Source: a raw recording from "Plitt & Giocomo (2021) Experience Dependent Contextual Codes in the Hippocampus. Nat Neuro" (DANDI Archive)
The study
Head-fixed mice run along virtual-reality tracks whose appearance is blended between two extremes (morph 0 and 1) while hippocampal CA1 is imaged through a cannula. The authors ask how prior experience shapes the way CA1 represents position and context. Frequent morph mice saw all blends equally often; rare morph mice mostly the extremes.

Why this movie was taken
It is one of many sessions collected to relate CA1 activity to position and morph, and was not chosen for its content. Awake male mouse F3 (CaMKII-cre hemizygous, frequent morph); two-photon imaging of the pyramidal layer, GCaMP6f in excitatory neurons (AAV1-CAG-FLEX), brighter as calcium rises. Left: fluorescence. Right: rise above each pixel's clip median divided by local noise; active cells are bright spots, fine speckle is noise. 140 frames, 0 to 44.95 s, about 0.32 s apart, each averaging 5 raw frames, aligned and smoothed over neighbours, so fast events are blurred. Scale not recorded. Laps: 39 (morph 0.5) to 0.9 s; 40 (morph 0) 2.8-17.7 s; 41 (0.5) 19.7-33.2 s; 42 (0.5) from 44.4 s. Reward 12.6 s (350 cm); licking 6.0-14.1 and 23.2-32.4 s. Speed lowest (5 cm/s) at 12-14 s; running continues between laps.

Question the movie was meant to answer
Which cells become active, when, and does their activity relate to track position, morph, reward or running?

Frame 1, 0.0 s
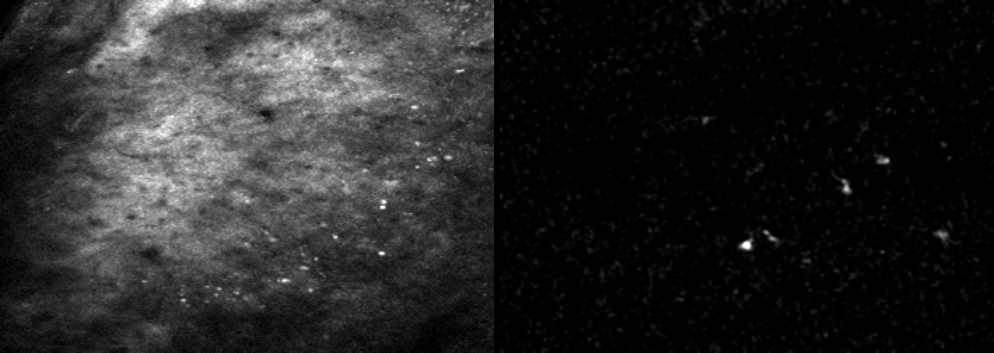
CA1 pyramidal neurons form a thin sheet of cell bodies that combine CA3 and entorhinal input into sparse output. In other recordings, many fire only in one stretch of a track (place cells), and some change or lose that field when the surroundings change. Spikes open voltage-gated calcium channels, and GCaMP6f brightens as it binds the calcium, rising quickly but decaying over hundreds of milliseconds, so each signal outlasts its spikes. Blending the track's appearance tests whether the population switches between stored maps or shifts gradually, and how that depends on experience.

As the mouse finishes lap 39, on the ambiguous 0.5 morph, CA1 is in a sparse state: about five sites stand clearly above their own baselines, one strongly, while most of the labelled tissue stays near rest. Two of the active sites are elongated, and one has a thin tail, so calcium is probably elevated in a dendrite as well as, or instead of, a soma. The broad fluorescence is mostly resting indicator in densely packed cells and neuropil. Many of its small bright points have no matching rise, so they are not newly active; they may be strongly expressing or autofluorescent structures. These active cells could be coding the track's end, but one frame cannot separate that from running or chance firing.

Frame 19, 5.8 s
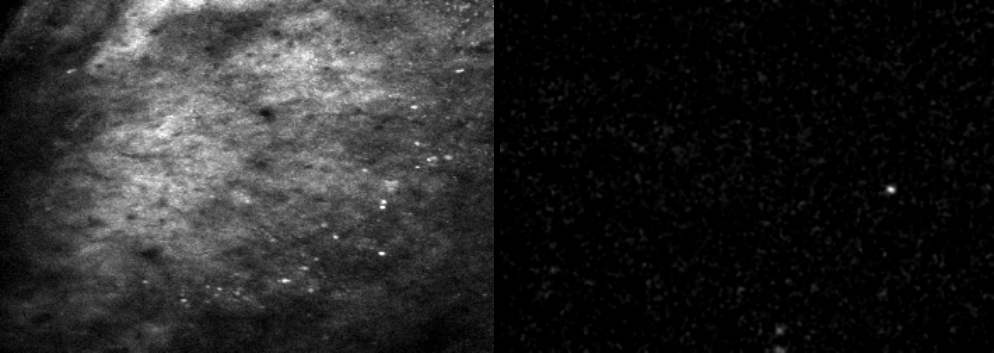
CA1 stays sparse, but which cells are active turns over within a second or two, as expected if each neuron fires briefly and then falls silent. The cells active at lap 39's end dim together by 1.0 s and are gone by 1.9 s, so they probably stopped spiking while calcium was pumped out and GCaMP6f released it. One different cell is strongly active at 1.9 s, between laps, so activity does not require being on the track.

As lap 40 (morph 0) starts, elongated sites elsewhere light up briefly, then two compact sites rise by 3.9 s. One peaks near 4.9 s with a short process beside it, strongly enough to show in the raw fluorescence, suggesting a burst that also raised dendritic calcium. A third cell right beside it rises later and is lit only at 4.2-5.2 s, so the two neighbours fire on different schedules. At 5.8 s the strongest is weaker but still active, while the other two have returned to baseline. This succession fits place cells with fields early on the track; only repeat laps can separate position from morph or running.

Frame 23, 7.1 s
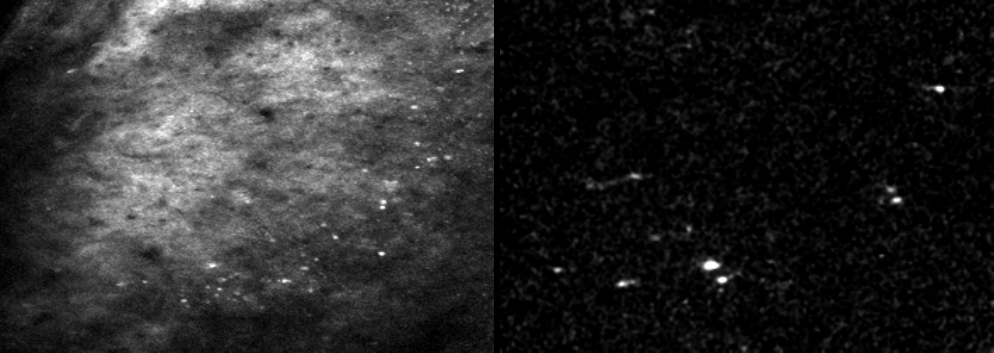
CA1 shifts from one active cell to a small, scattered group within about a second, apparently through overlapping bursts in separate neurons. Two neighbours start the sequence. One is faint at 6.1 s and strong by 6.5 s, with a short process lit beside it, and is already weakening at 7.1 s while the other is still growing and now shows in the raw fluorescence. Their different timing argues for two cells, not one soma with its dendrite.

An elongated site with a long thin extension, probably a dendrite, joins at 6.5 s, and a distant compact cell and another elongated site at 6.8 s. The cell left from early in the lap had been dimming until 6.1 s but brightens again slightly at 6.5-6.8 s, as an adjacent one rises, so it probably fired again before fading. Even nearest-neighbour CA1 place cells have no more similar fields than distant pairs in other mice (PMC12933062), so scattered recruitment is expected.

Licking began at 6.0 s, well before reward, so these cells could reflect mid-track position, reward anticipation or licking. The staggered, local rises make lick-induced brain motion an unlikely cause.

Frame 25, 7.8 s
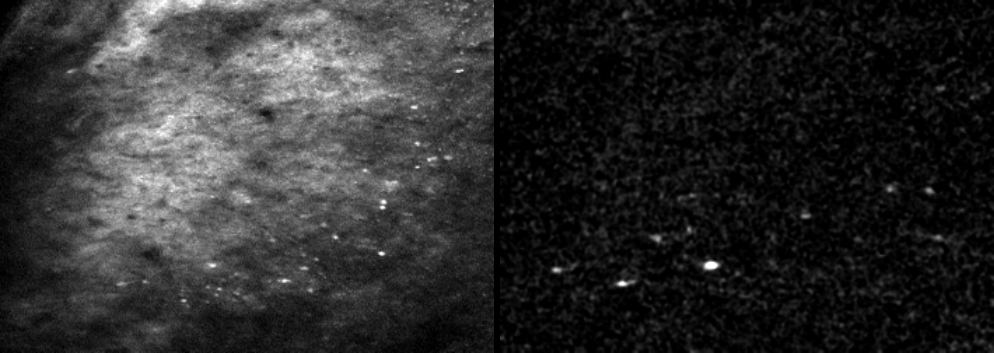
The small group recruited around lick onset is breaking up, with each neuron ending its activity on its own schedule. Of the two neighbours that began the sequence, the first is nearly back to baseline by 7.4 s, along with its short process, while the second stays strong and only begins to shrink by 7.8 s. The putative dendrite, the distant compact cell and the brighter of the adjacent pair also fade mostly within one frame. That speed fits GCaMP6f decay after brief bursts. The cell that stays strong and an elongated site near it probably kept spiking, although a large calcium load also clears more slowly.

Replacement is weak so far: one site near the strong cell has risen modestly since 7.1 s, and three faint ones appear elsewhere by 7.8 s.

Licking continues as several cells fall silent, so they do not track licking throughout. Lick onset, anticipation or short place fields crossed while running all remain possible.

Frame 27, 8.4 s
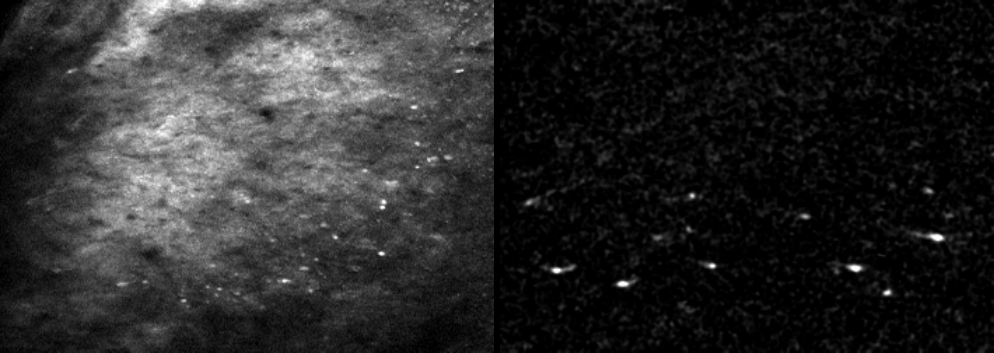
CA1 now brings in a second group of neurons as the strongest cell from the lick-onset group falls silent, so activity is handed over rather than dying out. That cell shrinks at 8.1 s and is much weaker by 8.4 s, no longer standing out in the raw fluorescence, as expected if spiking stopped and calcium is being cleared. The elongated site near it stays strong, so it probably kept spiking.

Of the faint sites at 7.8 s, one becomes strong by 8.1 s with a thin process lit beside it, probably a dendrite invaded by back-propagating spikes; another vanishes, and two change little. A separate neuron appears at 8.1 s and is strong by 8.4 s, while a compact neighbour follows more weakly. Another site with a short process also strengthens, and a distant elongated one appears last.

Licking continues and reward is still four seconds away, so reward delivery cannot explain this. Successive place fields or growing anticipation could.

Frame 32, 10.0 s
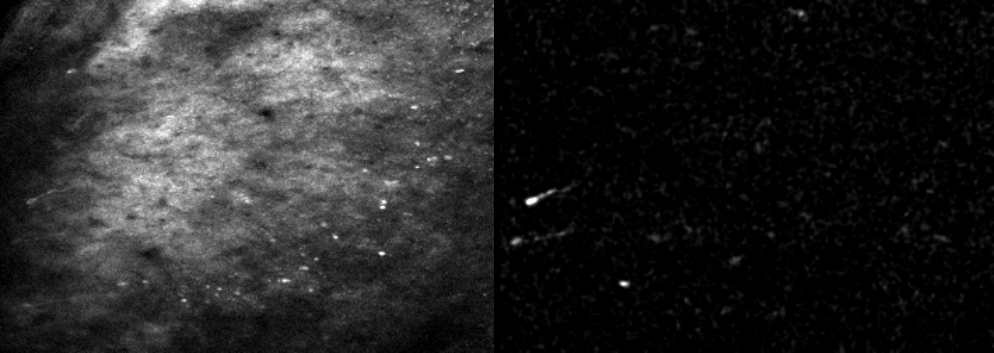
One neuron now dominates CA1 while most of the second group falls silent. The elongated site that was faint at 8.4 s is strong by 8.7 s, peaks around 9.1-9.4 s and shows as a bright line in the raw fluorescence. Its thick end is probably a soma and the long extension a dendrite lying in the imaging plane, suggesting a burst whose back-propagating spikes opened dendritic calcium channels. By 10.0 s the far part has faded most. Thin dendrites usually clear calcium faster because of their high surface-to-volume ratio, though their weaker signal also reaches the noise sooner.

A nearby site with a similarly oriented process appears by 9.7 s, probably a second neuron, since apical dendrites run roughly in parallel here. Of the earlier group, only one compact cell stays bright, now smaller; the others fade on separate schedules.

Licking continues as the active group shrinks, which weakens steadily growing anticipation as the cause; successive place fields remain plausible.

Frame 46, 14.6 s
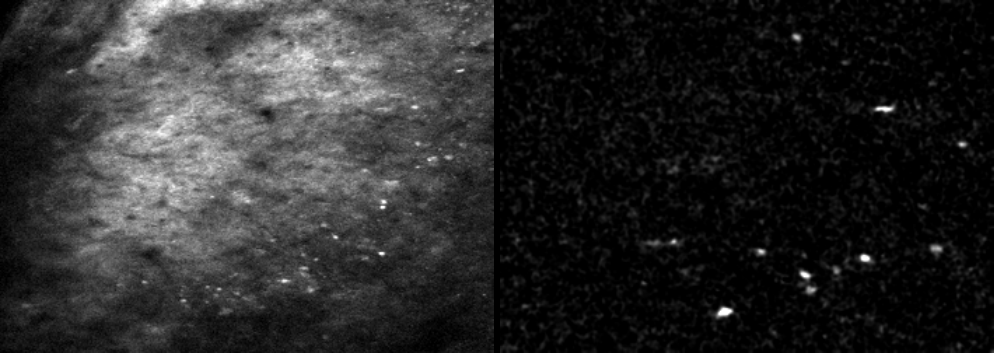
CA1 surges about a second before reward, then falls nearly silent as the mouse slows and collects it. A broad neuron takes over first, strong at 10.7-11.3 s and fading by 11.6 s. By then eight sites are strong across the field, including a newly active neuron whose soma and dendrite show in the raw fluorescence; the neuron that dominated at 10.0 s has faded, while its neighbour stays lit. Most are already weaker by 12.3 s, before reward at 12.6 s, and only faint remnants remain at 12.9-13.9 s. Licking continues through this quiet, so these cells do not simply follow licking. Slowing to about 5 cm/s probably withdrew running-related drive. The diffuse fluorescence also falls about 3%, but the tissue stays as sharp as before, so defocus is an unlikely cause and the neuropil may have quietened too.

By 14.6 s several sites active at 11.6 s return, joined by new ones, with the mouse only some 25-30 cm further on. It may be leaving the same place fields as it speeds up, or the group may be reactivated in a sharp-wave ripple, which this sampling cannot resolve. The pre-reward surge revives reward approach or anticipation: some CA1 fields in other mice are anchored to reward (PMC12229899).

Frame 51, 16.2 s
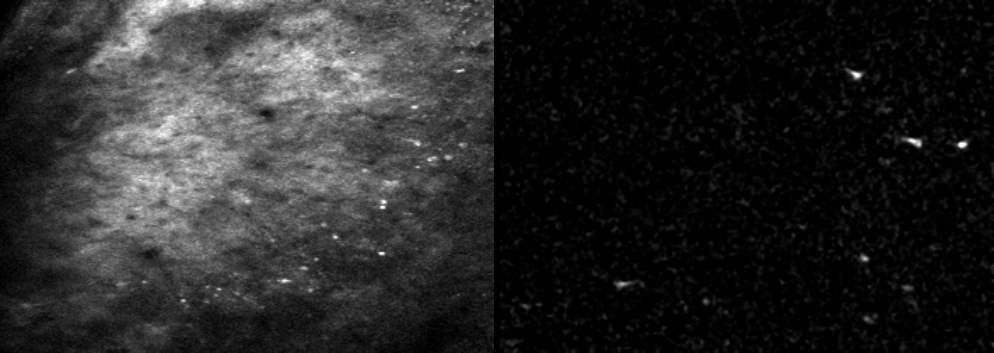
CA1's post-reward group peaks within about a third of a second, then gives way to different neurons as the mouse runs toward the end of lap 40. At 14.9 s, while most of the 14.6 s cells stay lit, several others join: a previously faint compact cell becomes strong, a soma with a short process appears, and a beaded thin line, probably a dendrite, lights beside another new site. The earliest cells dim by 15.2 s and most of the rest by 15.5 s, but two compact cells stay bright through 15.8 s, suggesting continued firing.

By 16.2 s three tapered sites, probably somata with proximal dendrites, have strengthened elsewhere; two were faint at 15.8 s.

Licking stopped at 14.1 s, so it does not drive this group. Ripples usually last under about 0.1 s, so staggered onsets and differing durations weaken a single-ripple explanation, though several ripples remain possible. Successive place fields after reward fit better.

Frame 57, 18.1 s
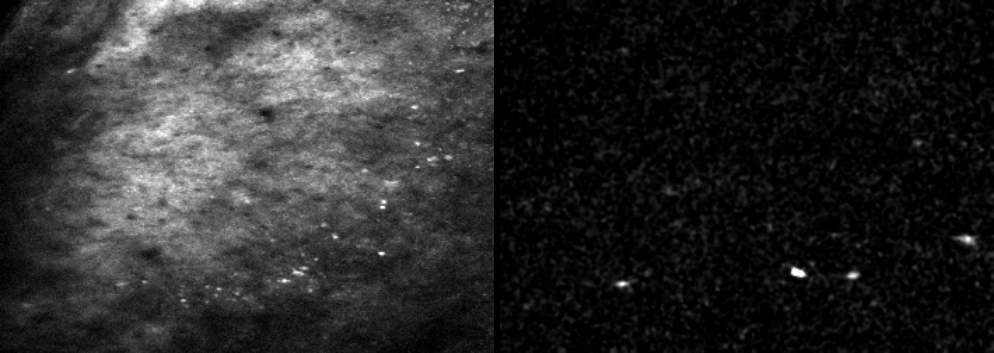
CA1 hands activity from one small group to another as lap 40 ends, and the new group starts before the track does. The tapered neuron strengthens to a peak around 16.5-16.8 s, its proximal dendrite lit with the soma, then decays to a trace by 18.1 s. Nearby, a second neuron rises as the first fades, peaking near 17.1-17.5 s, so the two are offset by roughly half a second. A distant compact cell is strong at 16.5-16.8 s and nearly gone by 17.5 s, and a neuron cut off by the field edge bursts at 16.8-17.1 s.

Three other sites are faint at 17.5 s and grow after the lap ends at 17.7 s, the strongest now visible in the raw fluorescence. The track's disappearance therefore did not start them, though it may have boosted them; end-of-track fields or running could also explain them.

One of the tapered sites from 16.2 s nearly vanishes by 17.1 s, then brightens again by 17.8 s in the same place, probably a second burst from one neuron rather than slow calcium clearance.

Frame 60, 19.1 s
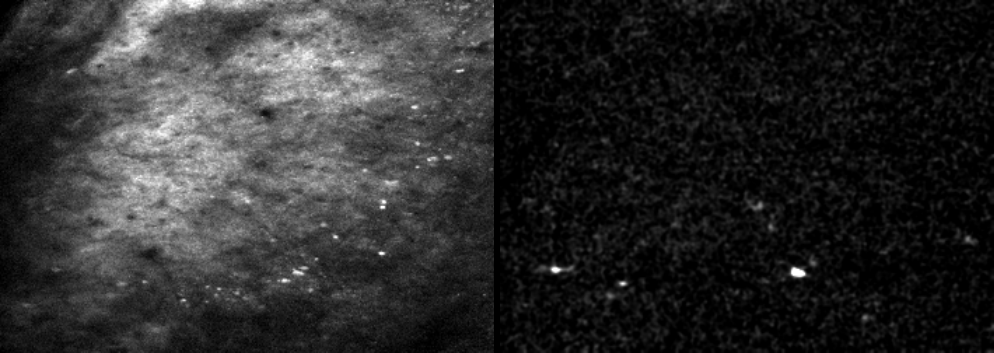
Between laps, one CA1 neuron sustains its activity while most of its companions fall silent and another neuron is recruited. The strongest cell from 18.1 s stays bright in every frame through 19.1 s. A single burst would normally have decayed noticeably by then with GCaMP6f, so the cell probably kept spiking. Its neighbour is faint by 18.4 s and gone by 18.8 s, and the distant tapered site fades after 18.4 s. A fourth cell dims more gradually.

The recruited neuron is absent at 18.1 s, faint at 18.4 s and strong by 18.8 s. A thin process then lights beside its compact body and is clearer at 19.1 s, probably a dendrite invaded by back-propagating spikes. It sits where a neuron fired mid-lap at 6.1-9.4 s, and the fourth cell is the compact one still bright at 10.0 s. So neurons active on the track also fire off it.

This onset comes after the track ended, without licking or reward, so none of these is needed to recruit a cell. Running, elapsed time or distance since the track's end could contribute; a repeat between later laps would test this.

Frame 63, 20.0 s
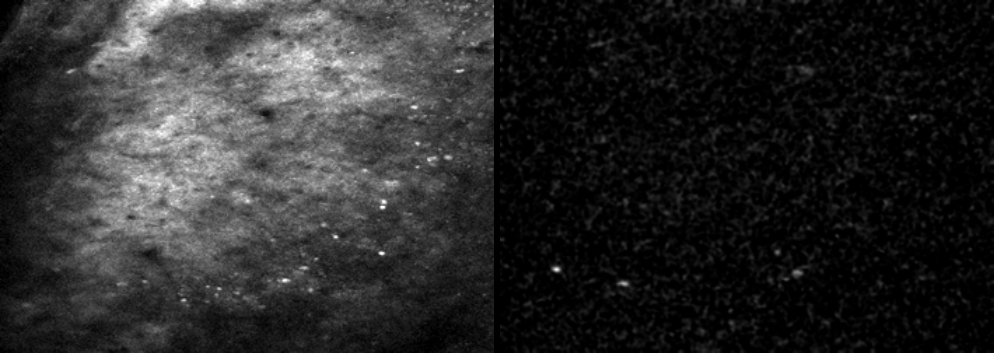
CA1 falls nearly silent as lap 41 (morph 0.5) begins, because the between-lap neurons wind down before a new group replaces them. The strongest cell is still intense at 19.4 s, shrinks by 19.7 s and is only a trace by 20.0 s, when it has also lost its spot in the raw fluorescence. After more than a second of sustained activity, this drop probably means spiking stopped and calcium was cleared. It begins about when the track appears at 19.7 s; because GCaMP6f lags spiking, the cell may have stopped just before, so the new scene need not have silenced it.

The recruited neuron loses its thin process by 19.7 s while its soma stays lit and dims more slowly, fitting faster dendritic clearance. The fourth cell changes little, suggesting continued low-rate firing across the lap boundary. The weak sites from 19.1 s fade by 19.4 s without developing.

Only faint candidates appear by 20.0 s, so lap onset itself has not yet recruited a strong response.

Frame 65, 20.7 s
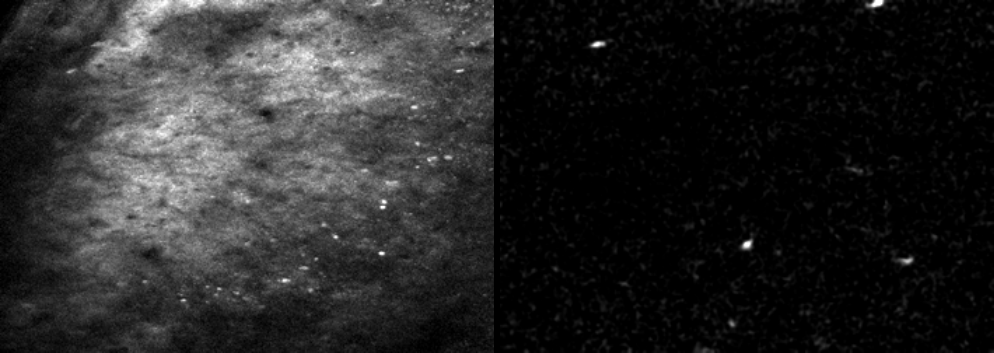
CA1 recruits a new group about 0.7-1.0 s into lap 41, while the last between-lap cells fall silent. The two remaining compact cells weaken by 20.4 s and are essentially gone by 20.7 s, so any firing that carried over into the lap was short-lived.

Four well-separated neurons replace them. An elongated site, a bare trace at 20.0 s, is already strong by 20.4 s. A compact, slightly tapered cell rises from nothing to moderate and then strong, and a fourth site follows from faint at 20.4 s. The site cut off by the field edge also grows over both frames and shows in the raw fluorescence; tissue beside it stays level, so this is not motion. Continued growth across two frames suggests sustained spiking.

Lap 40's first compact cells also strengthened about a second after its start, but they are different neurons: they stay silent here, and these four were silent there. That fits early-track fields that differ between morphs 0 and 0.5, though one lap of each cannot exclude other lap-to-lap changes. Two of the four have fired elsewhere: the compact cell was the strongest at lap 39's end, and the edge site burst near lap 40's end. They are therefore not pure lap-start cells. No licking or reward coincides.

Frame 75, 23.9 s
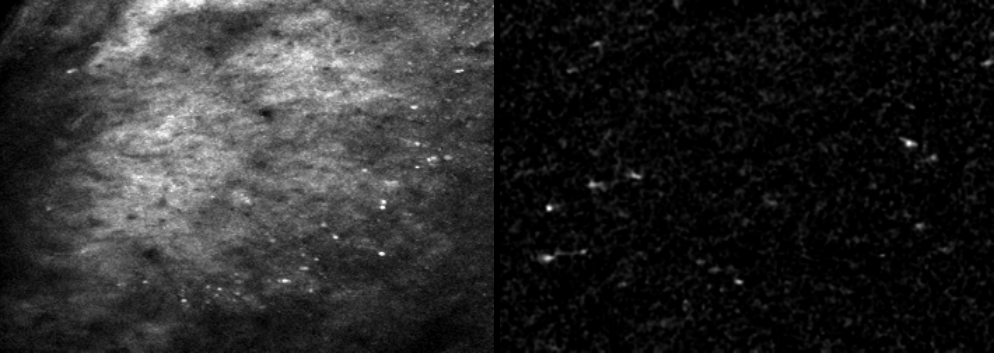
CA1 passes through two handovers in about three seconds as the mouse moves further into lap 41. The early-lap group fades through 21.3 s and is reduced to traces by 21.7 s, so its recruitment was brief, as expected for GCaMP6f decay after spiking stops.

A second group builds at different rates. One compact cell is bright at 21.7-22.3 s and gone by 23.0 s, whereas another grows strong by 22.3 s and stays so through 23.3 s, suggesting prolonged firing. An elongated pair also stays lit. Its two parts rise and fall largely together, so they are probably one neuron's soma and dendrite. It is the elongated site lit on lap 40 at 6.5-7.4 s, when the mouse was at about 165-210 cm; here it is lit from about 95 to 245 cm. That overlap fits one place field kept across morphs 0 and 0.5. A further cell rises from moderate at 22.3 s to the strongest at 23.0 s, visible in the raw fluorescence.

These rises precede licking at 23.2 s, so licking did not start them, though anticipation or track position could have. By 23.9 s the strongest cells are traces, while a tapered neuron and a cell with a thin process, probably a dendrite, have emerged after lick onset.

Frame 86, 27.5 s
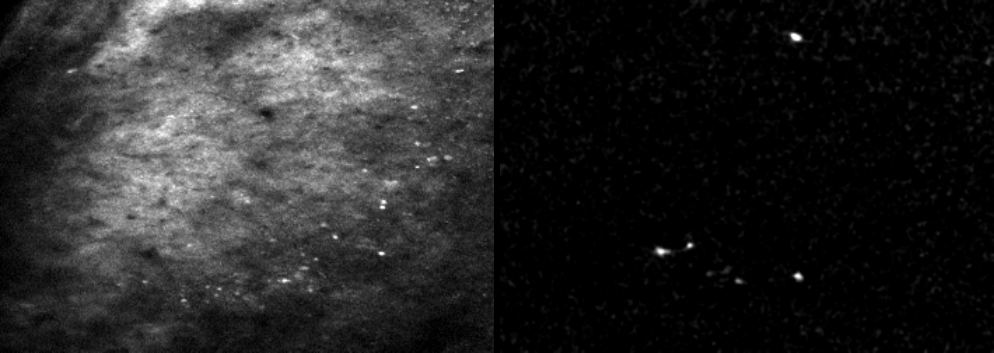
CA1 drops to near silence about a second and a half after lick onset, then runs through two more small groups while licking continues. Nearly every neuron lit at 23.9 s is a trace by 24.6 s, so steady licking does not by itself keep them firing.

By 25.2 s an elongated neuron beside the earlier tapered one and a distant compact cell are strong. As the elongated cell weakens, two others strengthen by 25.9 s, one of them faint earlier. These dim by 26.2 s, just as a site at the field edge peaks, and the tissue stays sharp, so the pause is probably real.

A second compact cell, just beside a site faint since 24.6 s, is strong at 26.8 s and still active at 27.5 s. A fine process linking two bright points strengthens over that time, probably a dendrite joined to its soma. A distant cell, strong from 27.2 s, is one of lap 40's pre-reward neurons, and it peaks at almost the same position (about 333 cm, against 329 cm then) although the morph differs and no reward comes. A place field is the simplest reading, though slowing and licking are also shared. The other strong pre-reward cells stay silent or weak here, so reward approach, morph or speed may matter for them.

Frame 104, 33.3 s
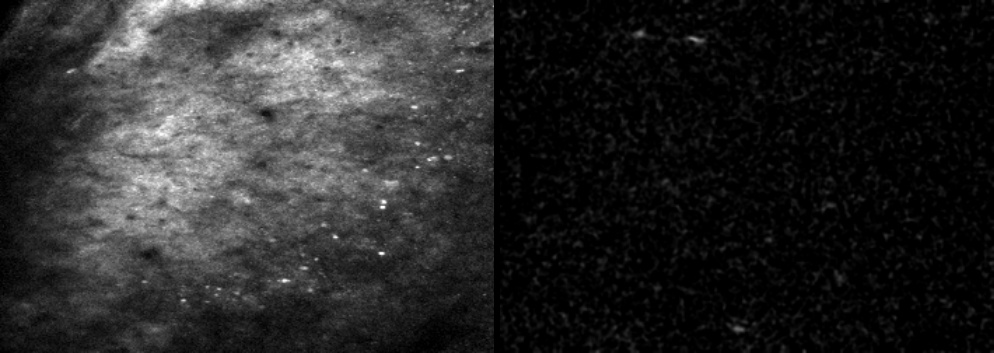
CA1 keeps cycling through small groups in the second half of lap 41, then winds down as the lap ends. The 27.5 s group is down to traces by 28.5 s, a fall consistent with spiking having stopped and GCaMP6f decaying. A different elongated neuron is strong at 29.4 s and nearly gone by 30.4 s.

The clearest handover is between two close neighbours. One, faint at 30.4 s, is strong at 30.7-31.4 s with a short process attached, probably its proximal dendrite; by 32.3 s it is silent, while the other, faint at 31.4 s, has become strong. Two compact sites flash at 31.4-32.0 s, one of them the neuron that sustained its firing between laps at 18-19.4 s, so that neuron also fires on the track. A weaker elongated site at 31.7-32.3 s, about 405-420 cm, matches one lit at the end of lap 39, also morph 0.5, and was dark at the end of lap 40: a tentative hint of a morph-dependent field.

No reward is listed for this lap, so its delivery cannot explain these cells. Most fade before the last lick (32.4 s) and the track's end (33.2 s), so neither silenced them; leaving place fields fits better. Unlike at the end of lap 40, only three faint sites remain at 33.3 s; morph or speed could cause that difference.

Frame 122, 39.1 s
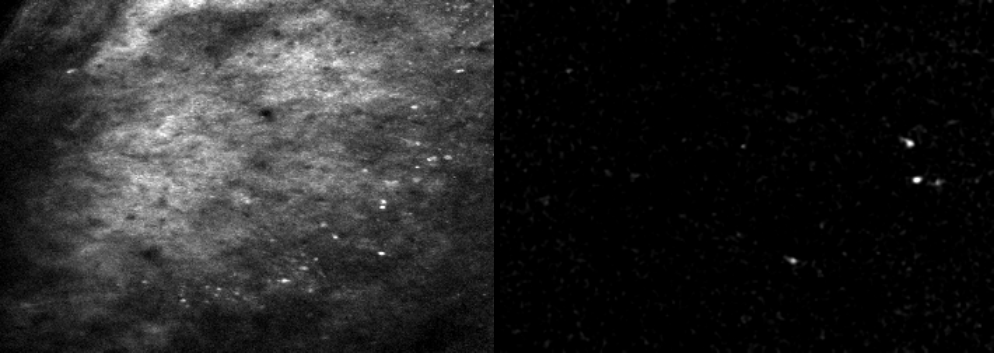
CA1 falls silent in the two seconds after lap 41, then restarts without a track: lap 42 does not begin until 44.4 s, and no licking or reward is listed. The silence is not immediate. One site faint at 33.3 s strengthens into a brief burst at 33.6-34.0 s, just after the track's end, alongside two weaker new ones, and all have gone by 35.2 s.

By 36.2 s a tapered neuron, a curved site and a cell farther off are active. A second later the tapered neuron is weak, while a new neuron nearby is strong, its thin process probably a dendrite. That cell is in turn a trace by 38.2 s, as a distant compact cell peaks. The compact cell is lit from 37.2 to 39.1 s, suggesting repeated firing rather than one ripple. Another tapered cell has joined by 38.8 s.

Three of these are neurons already seen on the track: the first tapered one at lap 39's end and lap 41's start, the compact one early in lap 40, and the last tapered one at 23.6-23.9 s. Visible track position cannot drive them here. Running, or elapsed time or distance, which CA1 neurons encode in other mice (PMC12712063), could. No neuron sustains strong activity as one did just after lap 40, so the track's end does not reliably evoke that.

